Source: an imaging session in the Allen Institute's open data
# Visual cortex falls quiet when a running mouse brakes to answer

This mouse did its visual task at a run. It was meant to lick when a picture changed, and it nearly always stopped to do so. Its primary visual cortex went through a matching sequence. A changed picture set off a burst of activity whatever the animal did next. If the mouse then braked, activity fell for about half a second to between a third and a half of its usual level, while about one neuron in twenty became more active. If the mouse ran on, there was no such hush.

The same column of cortex showed a partial division of labour by depth. Neurons near the surface lost most of their early response when a picture was repeated. Many further down signalled its disappearance, and others below them went on reporting which picture it had been while the screen was blank.

## The circuit and the task

In the textbook scheme, signals from the eye pass through the thalamus to layer 4 of primary visual cortex, then up to layers 2 and 3 and down to layer 5. The animal's state adjusts this flow. Running generally strengthens visual responses in mice and also recruits the main classes of inhibitory neuron (Pakan and colleagues, eLife, 2016).

Here 3,448 neurons were followed in one six-month-old female, in eight stacked planes 400 µm across and 40 to 314 µm deep. Excitatory and inhibitory neurons alike carried a calcium indicator, jGCaMP8s, concentrated in their cell bodies. The two kinds cannot be told apart here, though most should be excitatory. "Activity" means firing estimated from the calcium signal. Each plane was sampled about every 105 ms, so finer timings are averages over many flashes.

Layers were not marked. Cell bodies were small and crowded at 200–236 µm, about 85 µm² in cross-section, and larger at 314 µm, about 123 µm². My guess is that the planes at 200–274 µm lie in or near layer 4 and that the deepest touches layer 5, although the nominal depths are shallow for that.

The mouse, head-fixed on a running disc, was still in training. For an hour, one of eight natural photographs flashed for a quarter of a second, with half a second of grey between flashes. After ten or more flashes the picture changed, and a lick 0.15–0.75 s later earned water. Premature licks postponed the change. Five minutes of grey came before and after the task, and a short film ended the session.

The mouse ran for 85% of the task, and its median speed was 50 cm/s. It caught 34 of 39 changes in the first 13 minutes, when it also answered prematurely about 100 times, but only 5 of 93 in the last 19. Its feet detected more than its score shows. When running, it lost at least half its speed after 65% of changes, against 14% of comparable repeats. It braked on 66 of the 140 changes it missed while running, and on 31 of those it licked just too late.

## Braking hushes the column

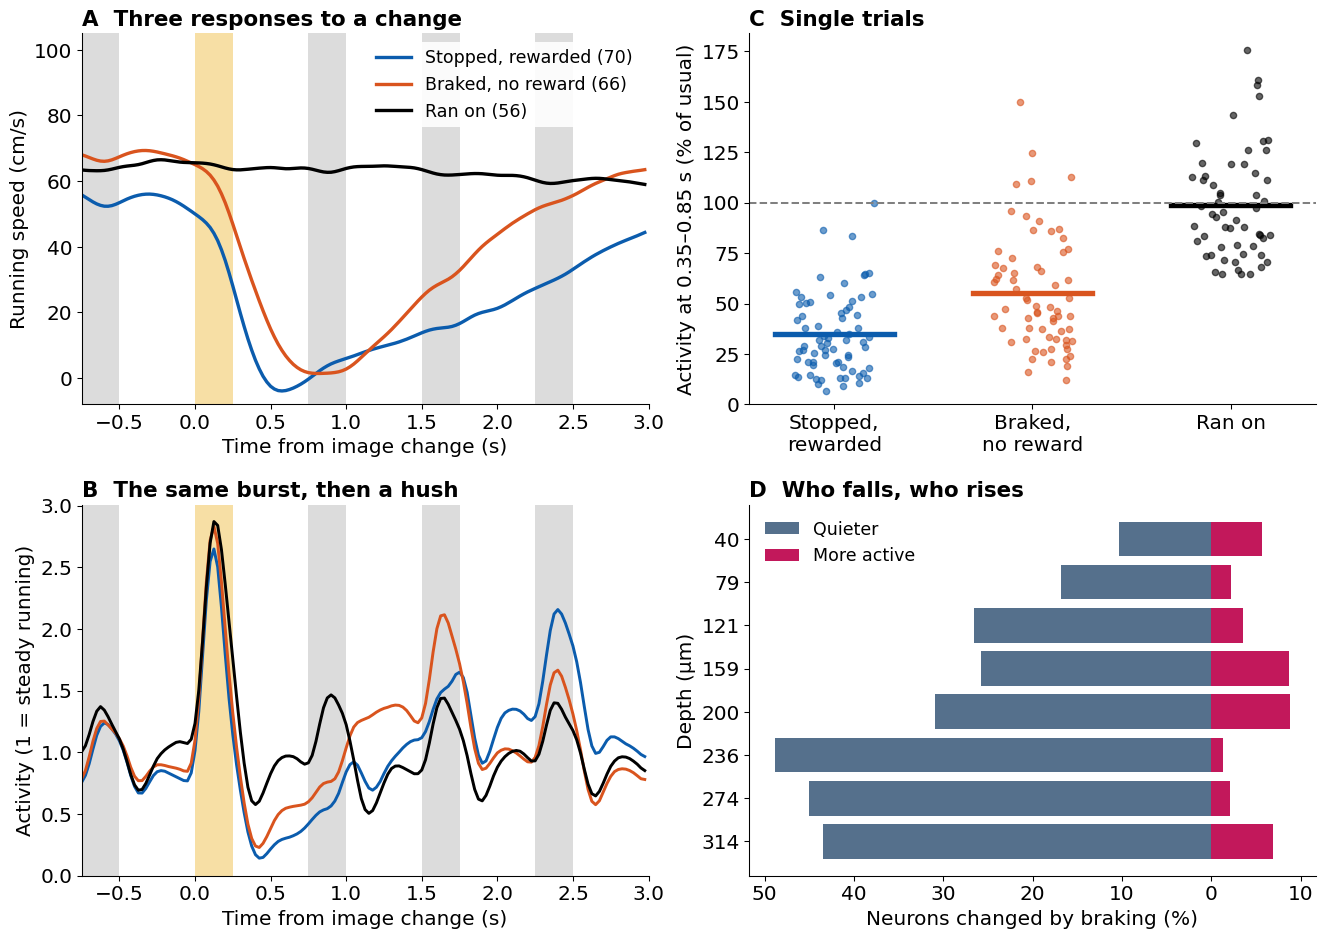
*Yellow marks the changed picture and grey its repeats. Numbers in brackets are trials.*

On rewarded trials the mouse had lost half its speed by about 265 ms and licked at about 465 ms. Between 0.35 and 0.85 s after the change, the neurons produced only 35% of the activity that normally followed that picture during running. They produced 55% when the mouse braked but earned nothing, and 99% when it ran on. Neither water nor licking was needed, since activity fell to 59% on 31 trials with braking and no recorded lick.

A third of all neurons were reliably quieter after braking, or about a quarter allowing for time in the session. Every plane took part, and the fall was deepest at 236 µm, where only 24% of normal activity remained. The response to the next flash shrank to 57% of normal. The two flashes after that overshot by about 30% as the mouse set off again.

The hush did not need a changed picture. More than 200 stops came well away from any change, three quarters of them with a premature lick. The gentlest third left 79% of normal activity and the hardest third 54%, much like unrewarded braking after a change. Yet stopping alone was not enough. During 17 fairly gentle stops in front of the plain grey screen, activity did not fall at all (114%, with a standard error of 10). The hush also weakened late in the session: unrewarded braking left 47% of normal activity earlier and 73% in the last 19 minutes. Running on, mostly a late habit, left about 100% in both periods.

A sudden stop can jolt the brain and dim the image. That did happen along one edge of the field, and no edge cells are counted here. Elsewhere the dimming followed activity. The least active tenth of neurons lost 0.3% of their baseline fluorescence, while the most active tenth lost 15%. Individual neurons dimmed at least twice as much after the picture that drove them best as after the one that drove them least. Movement of the tissue therefore seems a minor contributor.

Simple loss of the drive that running supplies fits poorly, because activity was 80–100% of its running level when the mouse stood still for longer. My guess is a brief wave of inhibition, or a dip in thalamic input, tied to the act of braking. The hush appeared at 150–250 ms, when the wheel was already slowing, so nothing shows that it leads the movement. A blink or eye movement could also contribute, and the eye could not be checked.

## A minority of neurons signal the stop

Against this background, 167 neurons (4.8%) became more active when the mouse braked. They made up almost 9% of the cells at 159 and 200 µm, only 1–2% at 236 and 274 µm, and 7% at 314 µm.

These neurons did not need a picture. During the separate stops in front of the grey screen, 86% of them brightened, compared with 49% of other neurons, which is chance. Their mean fluorescence rose by 6% there and by 8% during stops away from changes in the task. Yet 80% of them also distinguished among the pictures, so they are visual neurons that carry a movement signal as well.

Their response survives in a setting where the overall hush does not, which suggests two separate influences on the column. They might be inhibitory cells that help to impose the hush, or excitatory cells that running normally holds down. This session cannot decide, and slight tissue movement could account for some of the weaker examples.

## Repetition strips most of the early response from the upper layers

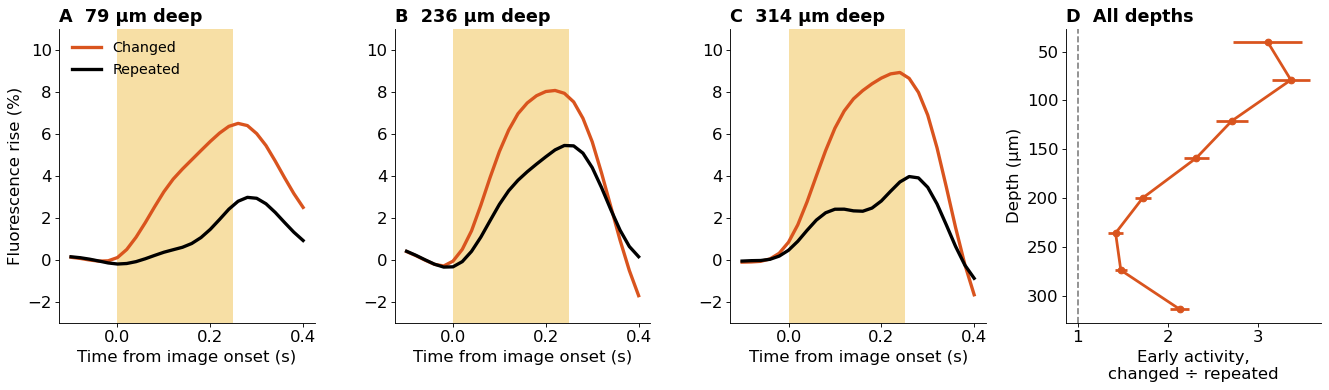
*Mean responses to the same eight pictures when changed and when repeated, with the mouse running at picture onset. Bars show 95% intervals.*

In roughly the first 160 ms, the population was 1.9 times as active for a changed picture as for the same picture repeated. One exposure was enough to remove the difference. On trials when the mouse ran on, so that braking could not interfere, the second flash was already at the level of late repeats. Overall, 23% of neurons reliably preferred the changed picture and 6% preferred the repeat.

The advantage of a change was 3.4-fold at 79 µm, shrank to 1.4-fold at 236 µm, and grew again to 2.1-fold at 314 µm. Busier deep neurons would give smaller ratios anyway, but the pattern also held for the rise above each plane's own pre-flash level. At 79 µm a change raised early fluorescence by 3.8% and a repeat by just 0.5%. At 236 µm the figures were 6.0% and 3.2%.

At 79 and 121 µm, only a quarter of neurons responded early to a repeat, against 70% in the three deepest planes. Activity in these two upper planes peaked about 125 ms after a changed picture appeared and about 225 ms after a repeated one. This mostly reflects fast responses dropping out, since cells that answered both peaked only about 20 ms later. From 159 µm downward the peak moved by no more than about 25 ms.

If the layer assignment is right, the input layer passes on a fairly faithful copy of each flash and the next stages discount what they have just received. Weakening of recently used synapses would do this, and a model built on such synapses has been found to resemble mice in this task (Hu and colleagues, PLoS Computational Biology, 2021). Inhibition tuned to the repeated picture could do it too.

## The cortex registers the changes that the mouse ignores

The early burst was 1.8 times the repeat response on rewarded trials, 1.9 times on unrewarded braking trials and 1.9 times when the mouse ran on. The population pattern identified the flash as a change on 93% of rewarded trials and 95% of run-on trials. All such readouts here refer to trials that were not used to build them.

The trials were not identical. In the first 150 ms the pattern differed from a repeat by 10–20% less when the mouse ran on. Activity before the change also predicted braking, but no better than the time elapsed in the session did. Both effects may reflect a slow shift in the animal's state.

The collapse in performance was therefore not a loss of the visual signal. It probably arose in circuits that decide whether a change is worth acting on, as thirst or motivation waned.

## Different depths occupy different moments of the flash

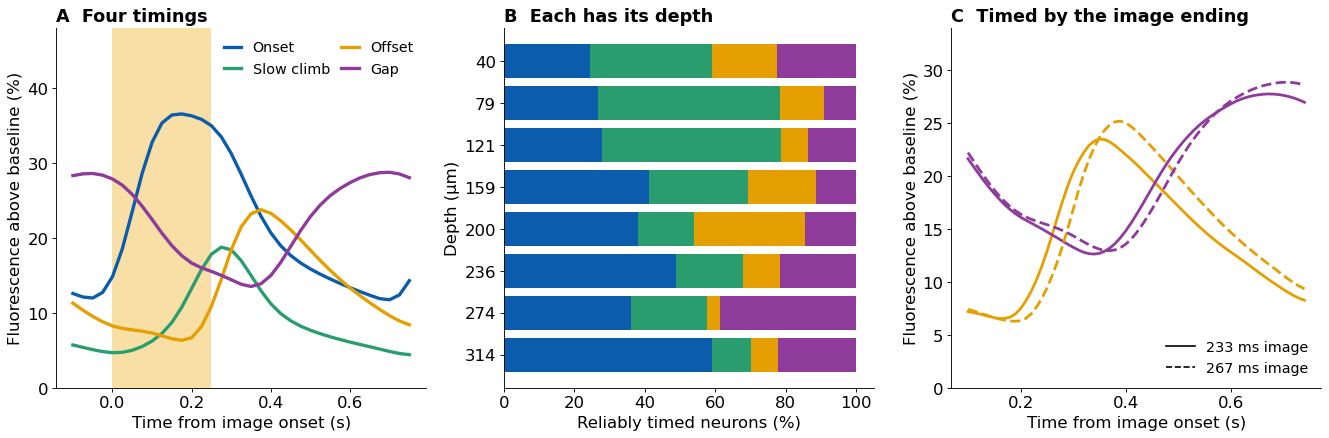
*Neurons grouped by when they were most active for their best picture, during repeats and steady running. Calcium signals blur each rise by several tens of milliseconds.*

Four fifths of the neurons had a repeatable time course. Their peak times form a continuum, which can be cut into four parts.

Onset neurons (39%) peaked within 190 ms and were commonest at 314 µm, where they made up 59%. Slowly climbing neurons (28%) built up until the picture ended, and made up half of the timed cells at 79 and 121 µm. Offset neurons (14%) peaked just after the picture vanished. They made up 32% at 200 µm but only 4% at 274 µm. Gap neurons (19%) declined during the picture and climbed during the grey that followed, and they reached 39% at 274 µm. Planes only 74 µm apart thus treated the end of a picture quite differently.

The display supplied an accidental experiment, because some flashes lasted 233 ms and others 267 ms. With the longer flash, offset neurons rose about 32 ms later and gap neurons about 36 ms later. Onset neurons were not delayed. Both late groups are therefore timed from the picture's disappearance, which rules out a slow response to its arrival.

Offset neurons probably inherit the reversal of local contrast that the retina and thalamus signal when a picture gives way to grey. Gap neurons reach half their rise more than 200 ms after the picture ends, which looks more like a slow release from suppression.

## The blank screen carries a second code for the picture

During the flash, 88% of neurons distinguished among the pictures, many only weakly. Between 250 and 430 ms after the picture had gone, 75% still did. That share rose from 53% at 79 µm to about 95% in the two deepest planes. Responsiveness is known to increase with depth in this area (O'Herron and colleagues, eNeuro, 2020), and here the gradient extends to a time when nothing is on the screen.

Activity in the gap identified the preceding picture on 98% of flashes, where chance is 12.5%. Running speed alone gave 15%, and the information survived removal of the glow from surrounding tissue.

The gap signal is more than fading calcium. In 16% of all neurons, and 39% of those at 274 µm, fluorescence reliably rose during the gap. Preferences also changed. Among neurons selective in both periods, only 23% favoured the same picture in flash and gap, although each preference on its own repeated 60–69% of the time. A readout suited to the flash scored only 41% in the gap.

This code needed no build-up. The very first gap after a change already identified the new picture on 93% of run-on trials. On rewarded trials, during the hush, that fell to 46%.

In the upper layers, ramping between familiar pictures is known mainly from VIP interneurons and is rare in excitatory cells (Garrett and colleagues, eLife, 2020). The deep gap neurons here are too numerous to be mostly VIP cells. My guess is that they carry a neural afterimage, produced as adapted inputs rebound. It could serve as a memory of the last picture, but nothing here shows that the mouse uses it.

## The old picture lingers for seconds

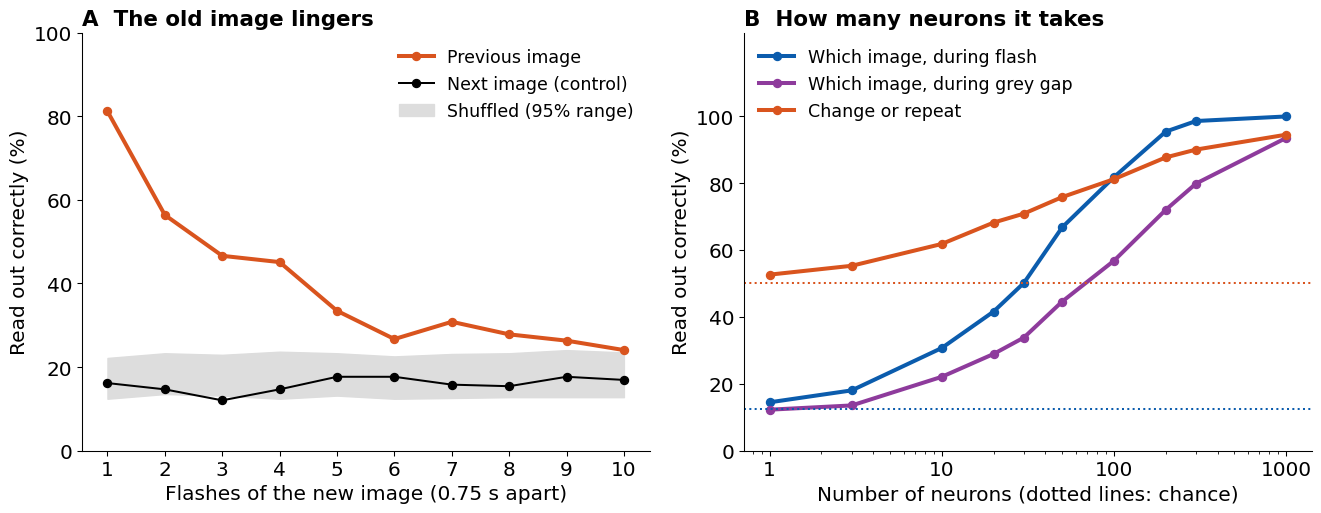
*Left: the previous picture can be read from activity long after it was replaced. Right: accuracy for randomly chosen groups of neurons.*

Although mean activity adapted within one flash, the pattern across neurons remembered for much longer. The first flash and gap of a new picture revealed which picture had come before on 81% of changes, against about 18% for shuffled labels. Accuracy was 56% at the second flash, 45% at the fourth, and still 26% at the ninth, six seconds after the change. The picture yet to come could not be read out, and running and licking did not reveal the old one.

Two opposite traces contributed. Neurons that had been active in the old picture's gaps stayed slightly more active, an effect that had faded by the third flash and may partly reflect lingering calcium. Neurons that had been driven by the old picture itself responded slightly less, and still did so at the fifth flash. In single cells the effect was modest. A strongly driven neuron's response to its best picture was about 8% smaller after pictures it also liked than after those it liked least.

A brief carry-over of firing on top of slowly recovering adaptation would explain both traces. Each is small, but across thousands of neurons they add up to a legible history.

## A few hundred neurons suffice, and the deepest are best

Fifty random neurons identified the picture on 67% of flashes, 100 on 82% and 200 on 95%. These counts are conservative, since fluorescence itself gave 94% with 100 neurons. The gap code was more thinly spread and needed about 1,000 neurons to reach 94%. Telling a change from a repeat reached 81% with 100 neurons and 94% with 1,000. Once the mouse had acted, 100 neurons ranked a braking trial above a run-on trial in 95% of pairs.

Depth mattered greatly. Fifty neurons at 314 µm identified the picture 89% of the time, against 54–65% for the planes from 79 to 274 µm and 40% at the top. The deepest cells were not the most active. They responded promptly and differed most consistently between pictures, perhaps because they pool many similarly tuned inputs. Their larger bodies may also give cleaner signals, although the equally large cells in the top plane did worst.

This information came with modest extra activity. Averaged over the task, the column was 12% more active than during the grey period afterwards, though 45% more than during the one before, which was quieter for unknown reasons. By contrast, the start of the film raised activity to 5.5 times the later grey level for a second. The film's first ten seconds evoked 3.1 times that level on first showing and 1.4 times on the second, although a surge of running accompanied that single onset.

## What one session can say

These measurements come from one column in one unusually hard-running mouse on one day, so they cannot show what training changed. They do show that the same picture meets a very different cortex depending on what the legs have just done. A comparison of hits with misses in this animal would have suggested that reward or decision silences visual cortex. Much of that silence also came when the mouse braked and never licked.

